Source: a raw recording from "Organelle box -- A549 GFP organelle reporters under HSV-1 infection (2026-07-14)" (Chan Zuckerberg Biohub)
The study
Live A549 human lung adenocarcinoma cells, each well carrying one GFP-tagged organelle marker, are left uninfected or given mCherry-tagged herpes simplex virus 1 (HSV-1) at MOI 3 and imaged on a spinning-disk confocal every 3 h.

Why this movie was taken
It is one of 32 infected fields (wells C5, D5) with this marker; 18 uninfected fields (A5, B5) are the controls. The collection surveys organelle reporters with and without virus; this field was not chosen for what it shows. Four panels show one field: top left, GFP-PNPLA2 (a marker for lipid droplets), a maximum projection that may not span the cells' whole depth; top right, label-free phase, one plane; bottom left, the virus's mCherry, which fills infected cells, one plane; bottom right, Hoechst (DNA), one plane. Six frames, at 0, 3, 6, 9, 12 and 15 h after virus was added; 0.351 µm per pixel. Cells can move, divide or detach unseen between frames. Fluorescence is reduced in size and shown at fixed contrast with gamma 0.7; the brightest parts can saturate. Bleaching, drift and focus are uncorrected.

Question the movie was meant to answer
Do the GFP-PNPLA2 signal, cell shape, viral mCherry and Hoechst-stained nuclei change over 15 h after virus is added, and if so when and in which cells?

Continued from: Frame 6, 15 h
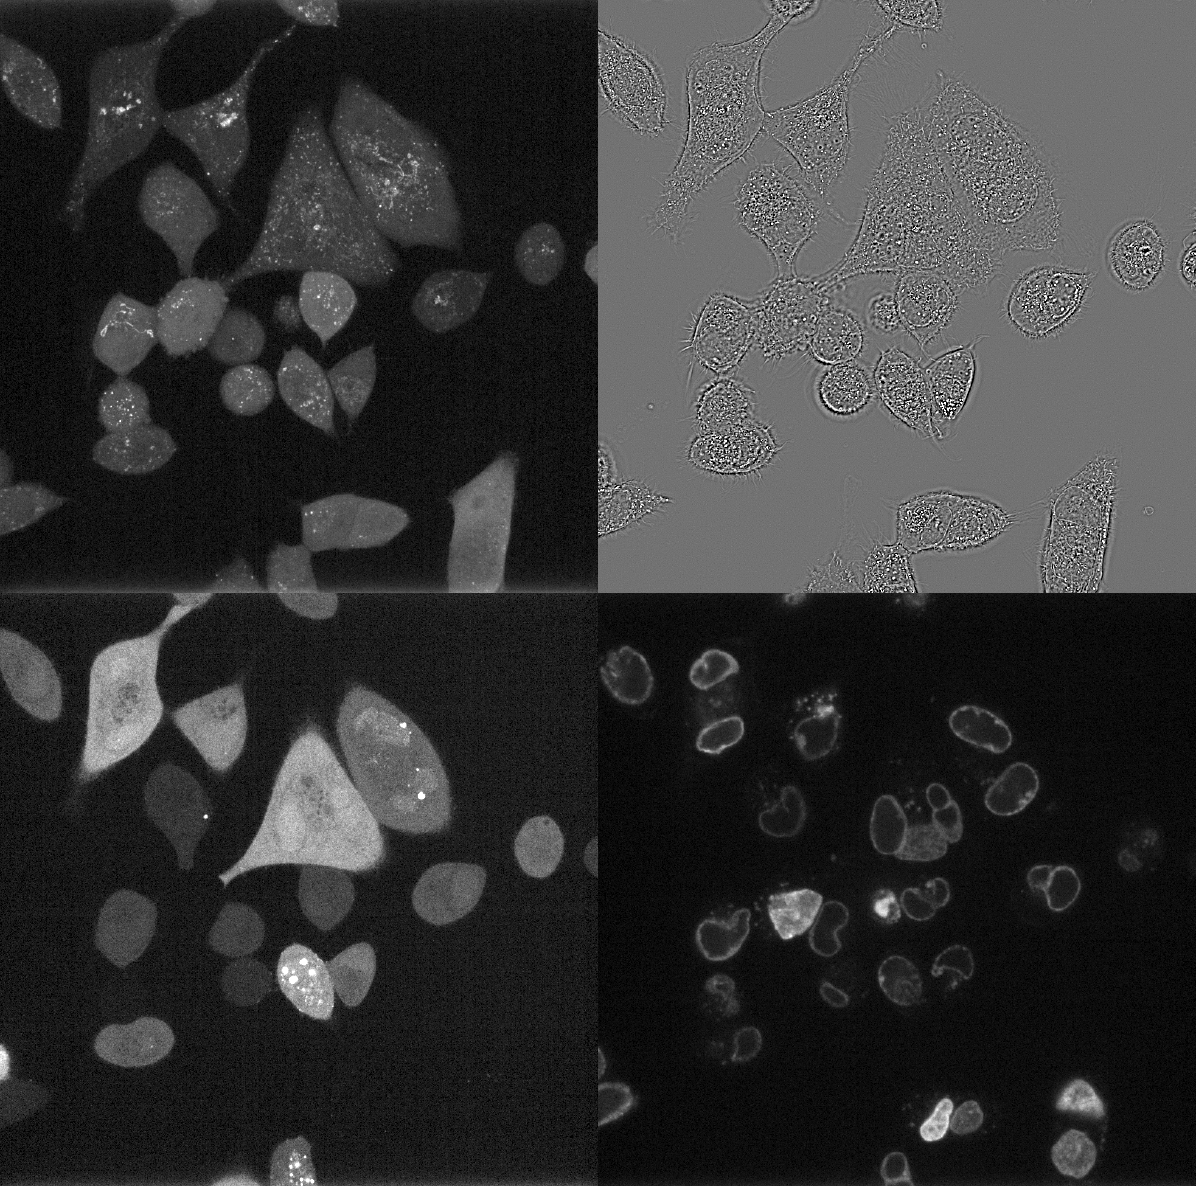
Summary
HSV-1 delivers its genome to the nucleus, where viral genes are expressed and viral DNA is known to push host chromatin outward. In these A549 cells, PNPLA2 marks where a triglyceride lipase sits, largely as puncta probably on lipid droplets.

From 0 to 3 h the reporter was silent while cells moved and the island loosened. At 6 h one multinucleated cell was faintly mCherry-positive, many dark neighbours had rounded and several dark nuclei already had Hoechst rims, so host changes preceded visible reporter. About ten cells were positive by 9 h. At 12–15 h expression rose steeply in some cells and appeared in others, while the middle and right-hand bridging cells and the central island cell stayed dark. This staggering probably reflects differing genome doses, entry times or host permissiveness.

Chromatin margination began at 6 h and reached most positive nuclei by 15 h; reporter overlay some rimmed nuclei, partly as bright intranuclear spots. PNPLA2 gathered near nuclei in several positive cells but stayed scattered in the triangular cell. Some cells respread while expressing virus, and no lysis of positive cells was visible.

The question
Largely yes. Viral mCherry is absent at 0–3 h, first faint at 6 h, and widespread but unequal at 9–15 h. Nuclei lose interior Hoechst and keep sharp rims from 6 h (about 8 of 20 measurable nuclei, then 11 of 12 positive ones at 15 h), while dark bridging cells keep filled nuclei; three uninfected fields show almost no rims. Rims can precede reporter: the pair's right cell at 6 h (mCherry at 9 h) and the upper-right cell by 9 h (mCherry at 12 h). Cell shape also changes with infection at field level: cell cover falls about 40% by 15 h here and 48–58% in two other infected fields, but rises 17–47% in the uninfected ones. In single cells rounding does not track mCherry. PNPLA2 puncta density roughly halves, but uninfected fields lose 41–52%, so the loss cannot be credited to virus. HSV-1 raised droplet number in astrocytes (PMC8280141); these puncta show no such rise, though they report lipase rather than fat. Juxtanuclear PNPLA2 clustering is clearest at 12–15 h but is neither universal nor exclusive to positive cells. Sampling every 3 h, possible bleaching or focus drift and the few fields compared limit timing and intensity claims.

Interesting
1. Among the nuclei brightest in Hoechst at 0 h, those of the central island cell and the middle and right-hand bridging cells belong to cells still mCherry-dark at 15 h. High dye retention or DNA content may mark less permissive cells, or Hoechst may hinder viral DNA synthesis. Confidence is low: in two other infected fields some very bright nuclei stay dark but others lie in positive cells. Test by relating initial Hoechst to reporter across all fields, varying dye dose and measuring viral genomes.

2. Bright mCherry globules form in the pair's left cell (small spots at 9 h, large by 12 h), in a bottom-edge cell and, by 15 h, in the upper-right cell, and lie mostly within nuclear outlines; similar globules occur in other infected fields. They could be nuclear protein aggregates, viral assemblies or the chaperone-rich domains known to form beside replication compartments (PMC2991270). Their place is fairly certain, their identity is not. Test with capsid, Hsc70 and ubiquitin staining in optical sections.

3. PNPLA2 forms juxtanuclear strands in the upper-right and left island cells at 15 h. Similar strands appear in another infected well but not in three uninfected fields at that time. Droplets may line up on microtubules, or the lipase may move onto other membranes. Confidence is moderate for the pattern and its link to infection, low for the cause. Test with a neutral-lipid dye, Golgi and tubulin markers, and nocodazole.

